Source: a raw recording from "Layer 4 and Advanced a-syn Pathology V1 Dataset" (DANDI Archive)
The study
The authors inject alpha-synuclein preformed fibrils, which seed Lewy-like aggregates, into mouse primary visual cortex (V1) and image neuronal calcium there months later, in layer 4 or at an advanced stage of pathology.

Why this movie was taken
It is one of many runs collected to follow V1 activity. It shows live Scnn1a-Cre:GCaMP8s mouse 1152, 5 months after injection; the file does not say whether it got fibrils or was a control. The run is labelled DG, read as drifting gratings; stimulus times are not stored. Two-photon imaging. Left: fluorescence of GCaMP8s, targeted mainly to layer 4 excitatory neurons, brighter when they fire; it does not label aggregates. Right: same field, dF/F against each pixel's 30th percentile in the clip, black 0% to white +71%; fine speckle is noise and embossed edges are tissue motion. The clip is a 60 s excerpt (raw frames 227-826 of 1500, 10 Hz), 4 averaged per frame, so 150 frames 0.4 s apart; brief events are blurred. Frames were rigidly aligned (shift up to 1 px), resized and smoothed; bleaching was not corrected. Scale not recorded; the picture may be rotated or mirrored. The recording was not chosen for its content and may be uneventful.

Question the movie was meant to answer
Which cells, if any, change in calcium signal during a visual stimulation run, when, where, and are any changes shared between cells?

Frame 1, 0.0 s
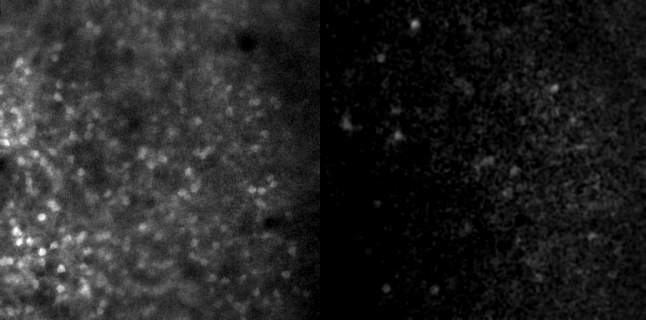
This is a population of excitatory neurons in mouse primary visual cortex, mostly layer 4, the main cortical target of visual input from the thalamus. When such a neuron spikes, calcium enters through voltage-gated channels and binds GCaMP8s, whose fluorescence rises quickly and then decays as calcium is cleared. In mouse V1 generally, neighbouring cells often prefer different orientations, so a drifting grating should recruit a scattered subset, while arousal or locomotion can shift many cells together. The run asks which cells respond and whether they do so together. Fibril-seeded alpha-synuclein could alter this activity, but this mouse's treatment is unknown and aggregates are unlabelled.

At this moment the network is mostly quiet, with sparse activity. Many small, round somata are visible amid diffuse neuropil signal, and the unlabelled dark gaps are probably blood vessels. Only about ten compact, soma-sized spots stand above their own baseline, scattered rather than clustered; the close-up shows a few weaker ones among noise. Most somata in the brightest group show little dF/F, so their brightness probably reflects indicator level, optics or steady calcium rather than a current rise. The active cells may be firing or still clearing calcium from earlier spikes; one frame cannot separate these, or link them to a grating.

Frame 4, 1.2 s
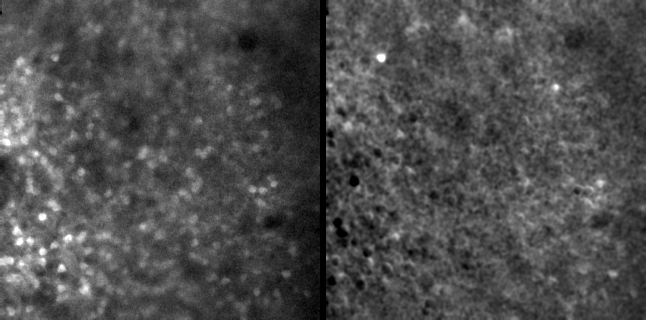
One neuron near the upper edge of the densely labelled side is probably firing repeatedly: its soma brightens step by step over the whole 1.2 s and now stands far above its baseline, as calcium enters faster than it is cleared. The trend begins before the wider change, so it is hard to blame on motion alone. Two other cells active at the start fade, consistent with calcium clearance after spiking has slowed or stopped, so activity is passing between individual cells.

At 1.2 s the tissue between somata brightens by roughly 20-30% across nearly the whole field. This could be shared activity in dendrites and axons, driven by a grating or by arousal or movement. The tissue also slips sideways in this frame by a small fraction of a soma, which embosses cell edges, so part of the change is motion. Most of the compact holes are bright somata that rise only about 6% while the neuropil around them rises about 20%: these neurons are not joining the rise, and few of them actually dim. One soma in the dense half does sit below its own baseline, and has done so since the start.

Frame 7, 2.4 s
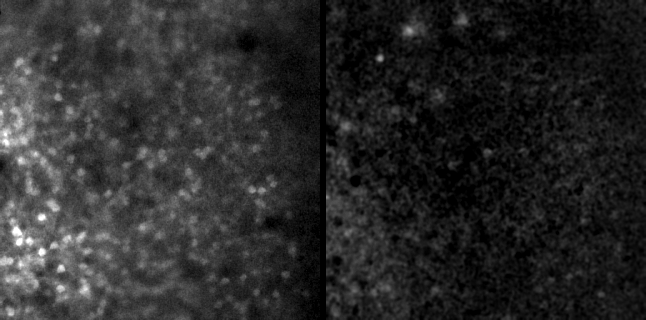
The broad rise has collapsed and the network is back near its quiet state, with a few local signals left. Between somata, dF/F drops by 1.6 s, partly recovers at 2.0 s, then falls close to baseline over most of the field at 2.4 s; the densely labelled side stays slightly raised. The embossed edges have gone by 1.6 s and the tissue is back in register, so the first peak included motion, while the smaller second rise is more probably brief shared neuropil activity.

The strongly active neuron near the upper edge peaks at 1.6 s, then fades, as expected when spiking slows and calcium is cleared. A second bright cell, on the sparser side, fades sooner. Meanwhile fuzzy patches along the top edge strengthen as the background falls, so they are probably local activity in neuropil or out-of-focus cells. Two weak soma-like spots also appear centrally at 2.0 s.

Some holes outlast the embossing although the tissue has returned, so displacement does not explain them; they are mainly somata that stay near their own baseline while the neuropil around them is raised.

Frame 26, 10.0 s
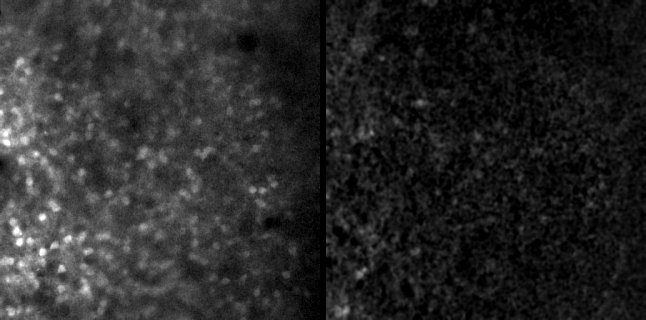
Activity passes between a few neurons while the background rises twice, most cells being active for about one to several seconds. The patch at the upper edge sharpens into a compact, bright soma by 4.0-4.8 s, stays raised through 9.2 s and is nearly gone by 10.0 s. It is therefore probably an active cell rather than neuropil alone, firing repeatedly. A neuron near the middle of the densely labelled side peaks at 4.8 s and is largely lost by 6.4 s, as calcium is cleared, while another below it is bright at 6.0-6.4 s.

On the sparser side, a tight group of neighbours rises by 4.8 s, with one cell strongest at 6.4 s; the group weakens, then another of its members rises again at 8.0-8.4 s. They may share input or tuning, but no grating can be assigned.

The first broad rise peaks at 5.6 s; embossing at 4.8 s shows some tissue motion within it. By 7.6 s it has collapsed. A second, at 8.4 s, is stronger on the sparser side and comes without clear embossing, so shared neuropil activity is the likelier source. One soma-sized hole persists at 6.4 s: the same neuron that was below baseline from the start, so it is quieter than its usual level.

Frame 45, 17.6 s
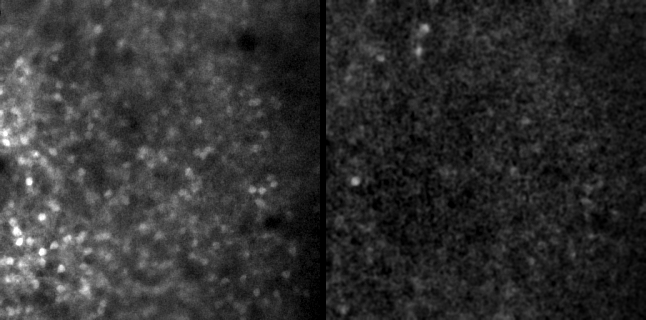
One neuron in the densely labelled half is probably firing repeatedly, holding its calcium high for more than 3 s. Its soma appears at 14.0 s, is strong by 14.4 s, dips by 15.6 s and is strong again from 16.0 to 17.6 s, and it is visibly brighter in the fluorescence itself than at 10.0 s. Because it rises while the surrounding neuropil is low and persists when the background lifts, this is local activity rather than motion.

The background lifts abruptly at 10.8 s, most on the sparser side, and several cells along the dense edge brighten with it; it collapses by 11.6 s. Another even rise comes at 15.6-16.0 s. Tissue sharpness and position barely change at either, so shared neuropil activity is the simplest explanation.

Other activity is briefer. A source at the top border peaks at 12.0-12.4 s and has largely faded by 13.6 s; one soma on the sparser side is bright at 16.0-16.4 s and gone by 17.6 s, as spiking slows and calcium clears. Two neighbours near the upper edge are then bright, one already weakly raised at 16.4 s, so they may share input. No single event can be assigned to a grating.

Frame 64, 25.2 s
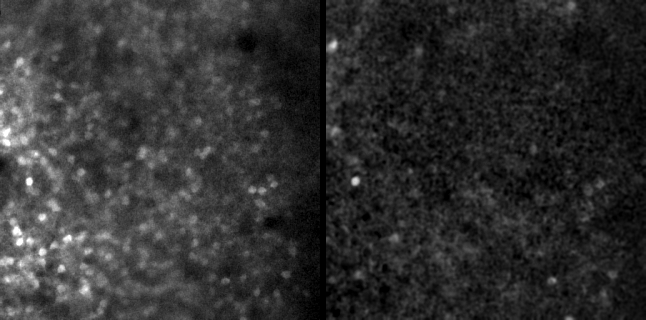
One neuron in the densely labelled half is probably spiking in repeated bouts: its calcium is raised throughout, yet waxes and wanes. It peaks at 18.8 and 22.8 s, 4.0 s apart, weakens between, and recovers by 24.8-25.2 s. It loses more than two thirds of its local signal from 18.8 to 21.2 s, so its calcium can clear quickly and each new peak needs fresh spiking.

A second cell near the field edge rises at 18.0 and again at 22.0 s and shares both peaks, but is weak at 25.2 s; a neighbour of it follows the same two bouts. The background is low at both peaks, so a broad rise did not create them. Each bout follows a broad rise, and those rises, at 17.2 and 21.2 s, are also 4.0 s apart. Such pacing suggests common drive, and a repeating visual stimulus would produce it, though two cycles cannot prove it.

Elsewhere, another neuron in the dense half appears at 21.2-21.6 s and fades by 24.0 s. The 21.2 s rise covers the whole field, lingers on the dense side at 21.6 s and then collapses; soma-sized holes there are mostly quiet somata that do not follow the neuropil. The wider rise at 25.2 s leaves the tissue sharp, so neuropil activity is likelier than a focus shift.

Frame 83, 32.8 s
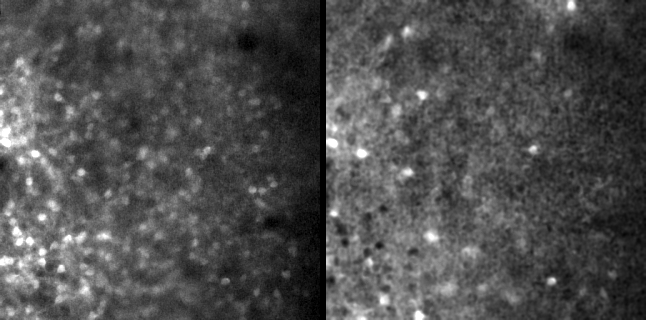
The network passes from an unusually quiet state to an abrupt, widely shared rise. The long-active neuron peaks a third time at 26.8 s, again 4.0 s after its last peak, then weakens to trace level by 30.4 s and is lost by 31.6 s, as expected when spiking slows or stops and calcium is cleared. The cell at the field edge shares that peak but falls sooner. This neuron was the soma-sized hole of the first seconds: activity lasting some 16 s lifts its baseline, so its ordinary quiet level reads as a dip.

The background rises again at 25.6 and 29.6 s, and at 29.6-30.0 s a small cluster of upper dense-half neurons brightens. By 31.6 s almost the whole field is below baseline, though somata stay sharp; neuropil activity has probably fallen.

From 32.0 s the neuropil brightens, first on the dense side, and by 32.8 s about 16 scattered somata stand out on both sides, while the long-active neuron does not rejoin. A grating onset or arousal could recruit such a mixture. The tissue barely moves and its cells stay sharp, so a depth shift is not needed; the soma-sized holes are mostly bright cells that rise less than the neuropil around them.

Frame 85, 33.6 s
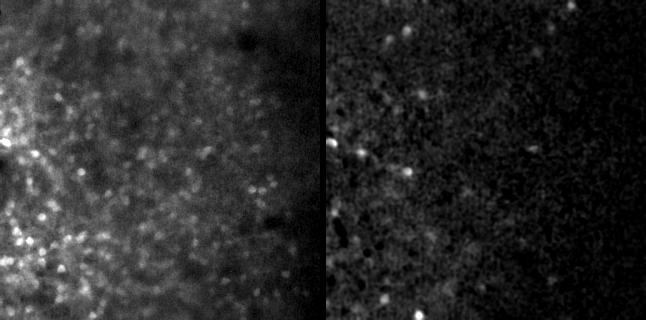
The shared rise ends within 0.8 s, and the recruited neurons separate by how long they hold their calcium. Neuropil signal drops in two steps: by 33.6 s the sparser side is back near baseline, while the dense side stays slightly raised. A neuron low in the dense half and two on the sparser side lose roughly half to two thirds of their local signal, as expected when spiking slows or stops and GCaMP8s calcium is cleared.

A cell at the edge of the dense half and one at the lower border do the opposite: both brighten further as the background falls, so they are still firing. A cell in the middle of the dense half holds its level. These opposite changes cannot come from a single focus shift, and favour real recruitment of some cells.

The soma-sized holes outlast the broad rise, but the somata in them lie close to their own baseline while the neuropil around them is still raised. They are therefore neurons that were not recruited; nothing shows that they were silenced or moved out of focus. Common drive, visual or arousal-related, is possible but unproven.

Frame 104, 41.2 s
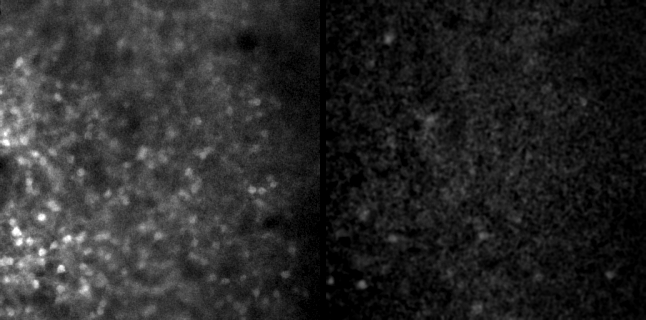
Activity passes from one set of neurons to another. The cell in the middle of the dense half and two near its edge weaken, are almost lost at 36.4 s, then return weakly at 37.2-37.6 s before fading by 38.8 s. That is a second bout about 4 s after the first rather than slow calcium clearance.

A lower group then takes over. The neuron at the dense corner brightens at 34.4 s, drops out by 36.0 s, returns at 37.6 s and peaks at 38.8 s; it is the field-edge cell that fired at 18.4, 22.8 and 26.8 s, so it keeps to the same pacing of about 4 s. A close neighbour peaks at 39.2 s, and another nearby cell strengthens through 40.0 s. Several sparser-side neurons join at 40.0 s, and nearly all are weak by 41.2 s. Shared input could explain this overlap, but their staggered peaks argue against a single synchronous burst.

The background falls at 34.4, 38.8 and 40.4 s, with a rise at 37.2-38.4 s between. Bright and dim tissue generally change by the same percentage in these swings, as indicator signal would; stray light would add equally everywhere. Shared neuropil activity is therefore the likelier source. The earlier holes close by 34.8 s as the surrounding neuropil settles.

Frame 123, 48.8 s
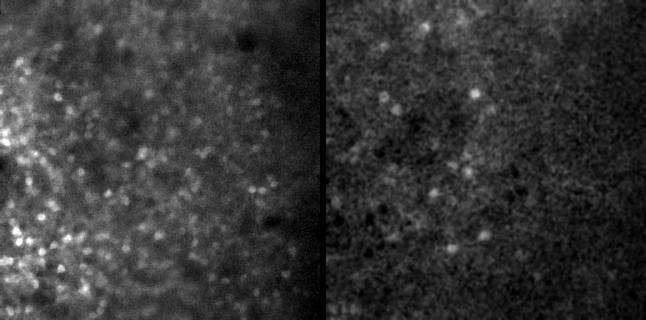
One neuron low in the dense half probably keeps spiking while two wider rises, at 44.8 and 48.8 s, pass around it. It appears at 44.8 s, is strongest from 45.2 to 46.0 s and is still raised at 48.8 s. Holding calcium through the field's darkest moment, at 47.6 s, makes its activity clearly local. A neighbour on its sparser side is bright at 44.8 s, fades by 47.6 s and peaks again at 48.8 s, as expected from two bouts of firing 4.0 s apart.

Before this, the dense-corner neuron fires again at 42.4 s, in step with its earlier bouts. After a quiet spell, the 44.8 s rise also recruits cells at the dense edge and on the sparser side. The latter have nearly gone by 46.4 s, while the edge group fades more slowly. The field then falls below baseline, but its somata stay sharp, so reduced neuropil activity is the simplest explanation.

At 48.8 s a largely different set joins, including a ring-shaped soma consistent with indicator excluded from the nucleus. Shared drive is plausible: the rises recur about every 4 s while the recruited cells change, as a repeating stimulus of changing orientation could produce. The soma-sized holes that return are neurons not taking part, since the tissue stays in place and sharp.

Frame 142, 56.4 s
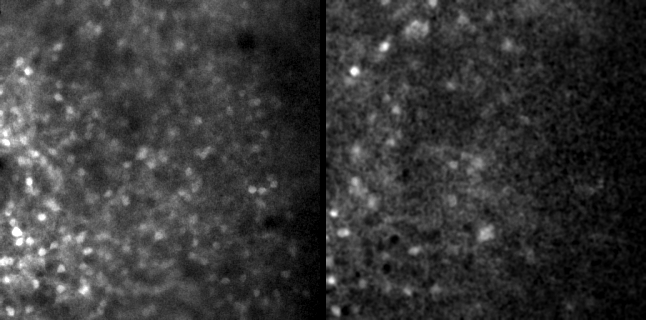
Neurons in the dense half are recruited in a staggered, overlapping sequence, one of the strongest shared episodes so far: active somata rise from about 8 at 51.2 s to more than 20 at 54.0 s. The 48.8 s rise first collapses, and at 50.4 s the neuron that was active from 14 to 30 s returns; it fires again from 54.0 s and peaks at 54.8 s, repeating its earlier spacing of about 4 s.

A neuron in the upper dense half, active at 49.2 s and nearly silent at 50.8 s, steps up at 51.6 s and peaks at 52.4 s, through renewed spiking, as an upper neighbour and a cell at the lower border brighten. At 54.0 s others join, including a very bright soma low in the dense half.

At 55.2 s much of the sparser background falls below baseline while these somata stay bright, so their calcium signals are clearly local; the neuropil has quietened first. By 56.4 s the low soma has faded, as expected when spiking slows and calcium clears, while an upper-edge neuron is still bright. A fuzzy sparser-side source also appears, at the neuron that fired at 44.8 and 48.8 s. Common visual or arousal drive is plausible, but different onsets and durations suggest cell-specific responses. The holes at 54.0 and 56.4 s are somata rising less than the neuropil.

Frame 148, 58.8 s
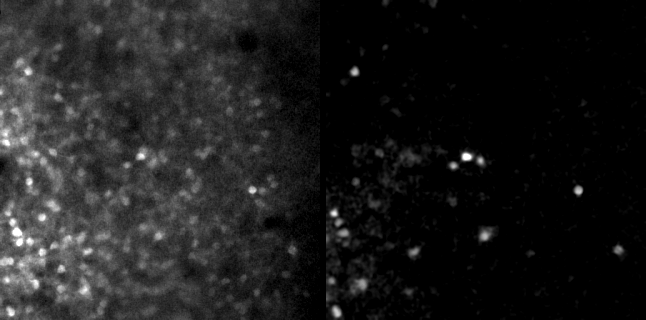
Shared recruitment reaches its peak and extends from the dense half into the sparser side: at 57.2 s about 33 of 82 neurons that were ever clearly active are raised together, the most in the run. Three adjacent neurons near mid-field begin to rise between 56.4 and 56.8 s, and all are distinct by 57.2 s. They hold their calcium through 58.8 s, so continued spiking is probable, but they peak at different times, which suggests shared input with cell-specific firing. Two of them had already been active together from 49.2 to 50.4 s.

The fuzzy source seen at 56.4 s gains a bright core and stays strong to 58.4 s, then starts to decline, so it probably includes an active soma with surrounding processes or out-of-focus signal. Farther out, another neuron appears abruptly at 58.0 s, peaks at 58.4 s and starts to fade, while one near the far edge strengthens by 58.8 s.

The background lifts at 58.0 s, mainly on the dense side, then falls across much of the field by 58.8 s. The active somata stand out through that fall, so their signals are local, while the dimming fits quietening neuropil. The recurrence favours shared visual drive, but no particular grating can be assigned.

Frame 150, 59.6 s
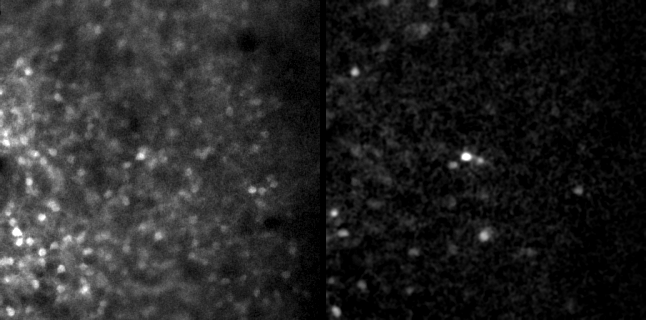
The late recruitment is breaking up, and the neurons separate by how long they hold their calcium. The brightest of the three neighbours near mid-field stays strong through 59.6 s, so it is probably still spiking, while its two partners weaken. The neuron at the far edge is almost lost within 0.4 s, and another on the sparser side fades more gradually, as expected when spiking slows or stops and GCaMP8s calcium is cleared. The source with the fuzzy surround stays raised, suggesting some continued firing, and several dense-side cells decline at different rates.

The background falls further at 59.2 s, then lifts by 59.6 s, even at the weakly labelled border. Cells that stay dim through this lift have probably lost calcium signal rather than simply dimmed with the field.

Over the minute, scattered neurons show overlapping activity with cell-specific timing, on a shared rhythm: background and active somata tend to repeat every 4.0 s. The same rhythm appears in four grating runs from this and other mice but not in a spontaneous-activity clip from this mouse, so it most probably follows the stimulus cycle. Which grating drives which neuron cannot be assigned.

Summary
Excitatory V1 neurons, mostly in layer 4, receive thalamic and local input; when they spike, calcium enters and GCaMP8s brightens, then dims as calcium is cleared. Over this minute, activity passed among scattered neurons, and both neuropil and active somata tended to repeat every 4.0 s. About ten somata were raised at 0.0 s, and small groups took turns until about 10 s. One dense-side neuron stayed active from 14.0 to 30.4 s, peaking at 18.8, 22.8 and 26.8 s, and returned with peaks at 50.4 and 54.8 s. A cell at the dense corner kept similar spacing. After a quiet spell, a wide rise at 32.8 s recruited about 16 cells on both sides. The neuropil signal fell within 0.8 s, while some cells kept firing. Further episodes followed at 37.6-40.0, 44.8 and 48.8 s. Dense-side neurons were recruited in sequence from 51.6 s, and about 33 cells were active together at 57.2 s, including neighbours near mid-field. Tissue motion clearly contributes to the first rises, at 1.2 and 4.8 s; later ones are mostly shared neuropil activity. A slow loss of signal, about 10% on the sparser side over the first 30-40 s, is probably bleaching.

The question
The movie answers much of this. Individual, scattered neurons change, typically for one to several seconds: compare the different sets at 0.0, 32.8, 48.8 and 59.6 s. Signals that persist while the background falls (46.4, 55.2 and 58.8 s) are the best evidence for local activity. Changes are shared: the set of active cells tends to repeat at multiples of 4.0 s, and the neuropil rises and falls by about 9% on the same cycle. The same 4.0 s repetition is present in all four other grating runs compared, one from this mouse, and absent from a spontaneous clip of this mouse. It is therefore most probably the stimulus cycle, which the file does not record. Neuropil in mouse V1 is known to respond to moving gratings more reliably than single cells do (PMC5519560). Different cells join on different cycles, with staggered onsets and unequal decays, as tuning would predict, but orientation cannot be assigned, and arousal may add to the largest rises. Nothing here shows an effect of alpha-synuclein.

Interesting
1. One neuron peaked at 18.8, 22.8 and 26.8 s, then again at 50.4 and 54.8 s. It may answer each cycle of a stimulus it prefers, or be driven persistently and modulated. Confidence is high for the spacing and moderate for visual drive. Spike inference at the full 10 Hz, aligned to stimulus times, would test it.

2. Three adjacent neurons rose within 0.8 s from 56.4 s and faded at different rates; two of them had been active together at 49.2-50.4 s. They may share input or tuning; confidence is moderate for the shared episodes, low for connectivity. Measure noise correlations and tuning over many trials after neuropil subtraction, then test connections by holographic stimulation.

3. Soma-sized holes appeared with many broad rises. Most are bright somata that stay near baseline or rise less than the neuropil around them, and one was simply the long-active neuron at rest. So many cells are not recruited when the neuropil is; active suppression remains possible but is not shown. Recording running and pupil size, with a static second fluorophore, would separate uninvolved, suppressed and displaced cells.

